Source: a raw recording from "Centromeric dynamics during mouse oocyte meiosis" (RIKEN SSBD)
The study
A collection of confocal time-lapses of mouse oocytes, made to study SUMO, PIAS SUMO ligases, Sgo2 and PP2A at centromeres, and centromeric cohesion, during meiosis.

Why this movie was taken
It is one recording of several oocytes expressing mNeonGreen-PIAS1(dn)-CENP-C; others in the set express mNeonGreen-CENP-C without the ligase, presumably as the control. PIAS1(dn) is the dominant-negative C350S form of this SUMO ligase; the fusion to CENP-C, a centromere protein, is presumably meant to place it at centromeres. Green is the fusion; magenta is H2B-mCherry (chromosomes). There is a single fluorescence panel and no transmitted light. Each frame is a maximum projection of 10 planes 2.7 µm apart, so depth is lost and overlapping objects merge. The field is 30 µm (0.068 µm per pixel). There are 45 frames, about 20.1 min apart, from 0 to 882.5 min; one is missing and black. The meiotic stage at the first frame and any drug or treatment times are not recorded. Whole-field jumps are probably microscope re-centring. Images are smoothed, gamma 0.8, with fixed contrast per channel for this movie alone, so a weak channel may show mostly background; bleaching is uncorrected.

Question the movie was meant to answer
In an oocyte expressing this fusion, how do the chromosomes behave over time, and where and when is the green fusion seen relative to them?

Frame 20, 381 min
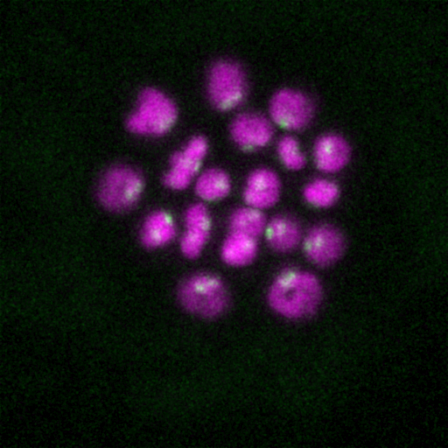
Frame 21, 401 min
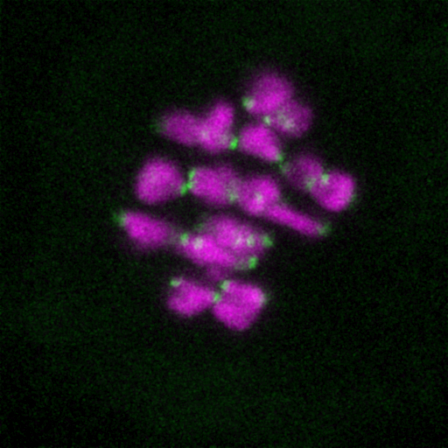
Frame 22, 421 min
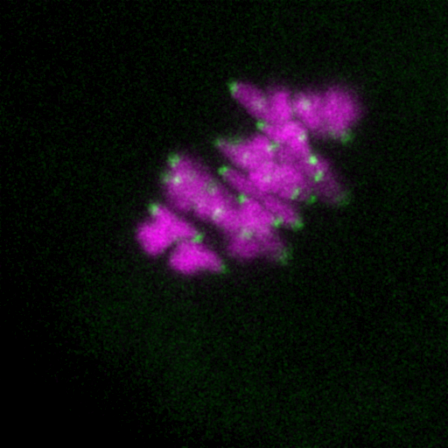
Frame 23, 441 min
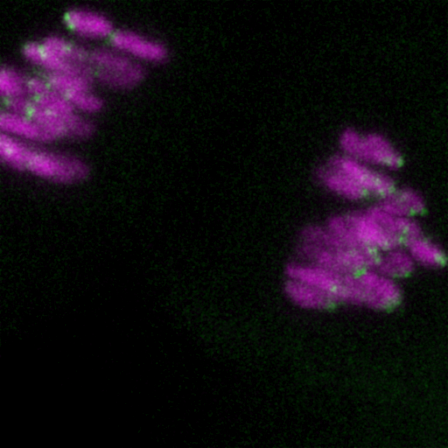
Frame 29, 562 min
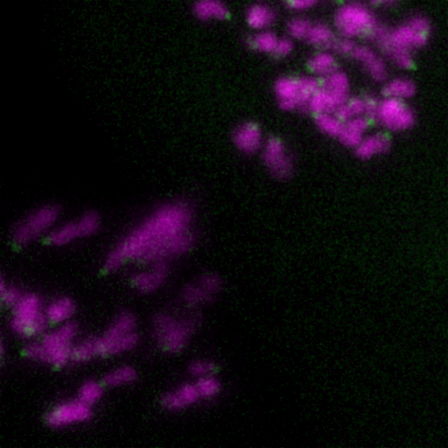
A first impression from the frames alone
Both sets loosen in the same interval, although division looks complete. Seen: at 501 min both sets are crowded and lie far apart, with dark space between two cytoplasmic regions. By 521 min both have opened into separate condensed bodies. Established: Cdk1 activity rises again after meiosis I in the oocyte. Polar-body chromosomes often clump or degrade, so a matching change there is not a given. Inference: a shared timer was inherited by both compartments, or they were still connected, and Cdk1 return or loss of a chromosome-clustering factor released both sets. It also coincides with focus dimming and loss of the arm coat, suggesting one cell-cycle switch.

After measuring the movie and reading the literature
Both chromosome sets loosen together after division
In one mouse oocyte, the chromosome clumps on both sides of the first meiotic division are seen to open between the same two pictures, 20 minutes apart; a second oocyte roughly repeats this, but in a third the polar-body set was still clumped after the egg's set had opened.

The tests needed to prove a shared timer or an open bridge (fast imaging, membrane marker, dye transfer, Cdk1 sensor) cannot be run on these movies. Of the tests that could be run, one came out against strict synchrony.

After anaphase I (421-441 min) both chromosome groups of this oocyte are clumped. At 501 min they are crowded; at 521 min both show separate condensed bodies. For the lower-left set this is well measured: area grows from 62 to 94 µm² and diffuse green falls from 31 to 12, with the green-to-red ratio falling from 0.27 to 0.15 at a fixed threshold. The upper-right set is cut by the frame edge in both pictures. It opens by eye, but its indices move between frames 25 and 26 already, and a control that cuts the lower-left set in half shows cropping alone can shift those indices about as much. Its onset is therefore bracketed to frames 25-28. A blur control shows that defocus could imitate the texture change, but not the area or ratio change of the lower-left set. The projection merges bodies and makes crowded chromosomes brighter, so exact degrees of loosening are not reliable.

Among 5 other movies, 2 test the claim. In PIAS1(dn) oocyte L23 both sets loosen around frames 28-29, but the polar-body set was partly out of view at frame 27 and never shown as compact as the oocyte set; it then re-clumps. In CENP-C oocyte L19 the polar-body set is still a coated crescent at frame 31 while the oocyte set has opened; missing frames hide the lag. The tally is 2 of 3 testable oocytes, one weak, one against. In all 5 other movies, with or without the ligase fusion, the followed set clumps and then loosens, so loosening itself is ordinary.

A dark trough separates two cytoplasmic areas, and their background levels diverge later. This is weak evidence against free mixing. Published timing puts abscission from about two hours or after the second spindle forms (PMC10654508), so 'division looks complete' is not a firm premise at 80-100 min.

The simplest account is the known rapid re-entry into M phase after meiosis I (PMC4418673), occurring at roughly the same time in two products of one cytoplasm. The cause is inferred, not seen. Loosening and coat loss go together in the sets that could be measured, but this does not prove one switch. The record does not discuss the event; the probable source paper could not be read. What remains new is a rough timing comparison in three oocytes.

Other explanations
1. Coincidence within coarse sampling, with real offsets (about 50%; compatible with the main account). For: 20-min frames, early UR change, L19: polar-body set still a crescent (CV 0.159, coat 56) while the oocyte set is open (0.215, coat 22); same direction at a fixed threshold (0.150 against 0.193; coat/red 0.61 against 0.39). Frames 29, 30, 32 are missing, so the lag is unknown. Against: by eye the main sets agree to one frame.
2. Cytoplasmic continuity as the needed cause (about 15%). For: division precedes likely abscission. Against: dark trough, diverging background (weak, depth), and a midbody cap reported to block leakage (PMC10654508).
3. Focus, viewing angle or cropping (about 5% for LL, about 15% for UR's onset in this exact interval). For: crop and blur controls reproduce CV changes. Against: LL area and coat/red; UR plainly open at frame 28.
4. Cohesion loss from PIAS1(dn) as cause of the onset (about 10%). For: wide scatter later, about 25-35 peaks in UR. Against: CENP-C-only L18 and L19 also declump.
5. Degeneration of the polar-body set (about 5% for frames 26-28). For: L23 polar-body set re-clumps by frame 31 (fill 0.81); LL keeps a blurred clump from frame 28. Against: it opens into condensed bodies first.

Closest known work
Nearest, opened in passages: PMC4418673, mouse oocytes: Cdk1 is partly inactivated at meiosis I exit and rapidly reactivated to enter meiosis II. Same transition; live timing of oocyte against polar-body chromosomes does not appear in the passages read. That comparison is all that is left as new, and here it rests on 2 of 3 oocytes.
PMC10654508 (opened): midbody cap and abscission timing; bears on connection, not on loosening.
PMC3256179 (opened): drug-induced symmetric meiosis I; no such timing in the passages read.
PMC12436617 (opened): separase control and cohesion; cites Ding 2018.
PMC8629431 (opened): sister kinetochore and cohesion change after meiosis I.
Ten searches found no direct report; the source paper remains unread.

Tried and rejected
High-pass CV as sole proof: rejected after the blur and crop controls. UR area and hull: rejected for cropping. Fill in L18 and L19: rejected, because background noise entered the mask. Peak counts as chromatid counts: rejected (projection merges). Compartment size was not fitted; that LL is the polar body is inferred (dimmer, leaves view). Coat loss as pure crowding: partly tested; LL coat/red falls 0.27 to 0.15, so it is not simply dimming of both channels, though gamma and smoothing limit the ratio. A Cdk1, membrane, dye-transfer or 2-5 min imaging test cannot be run on these files.

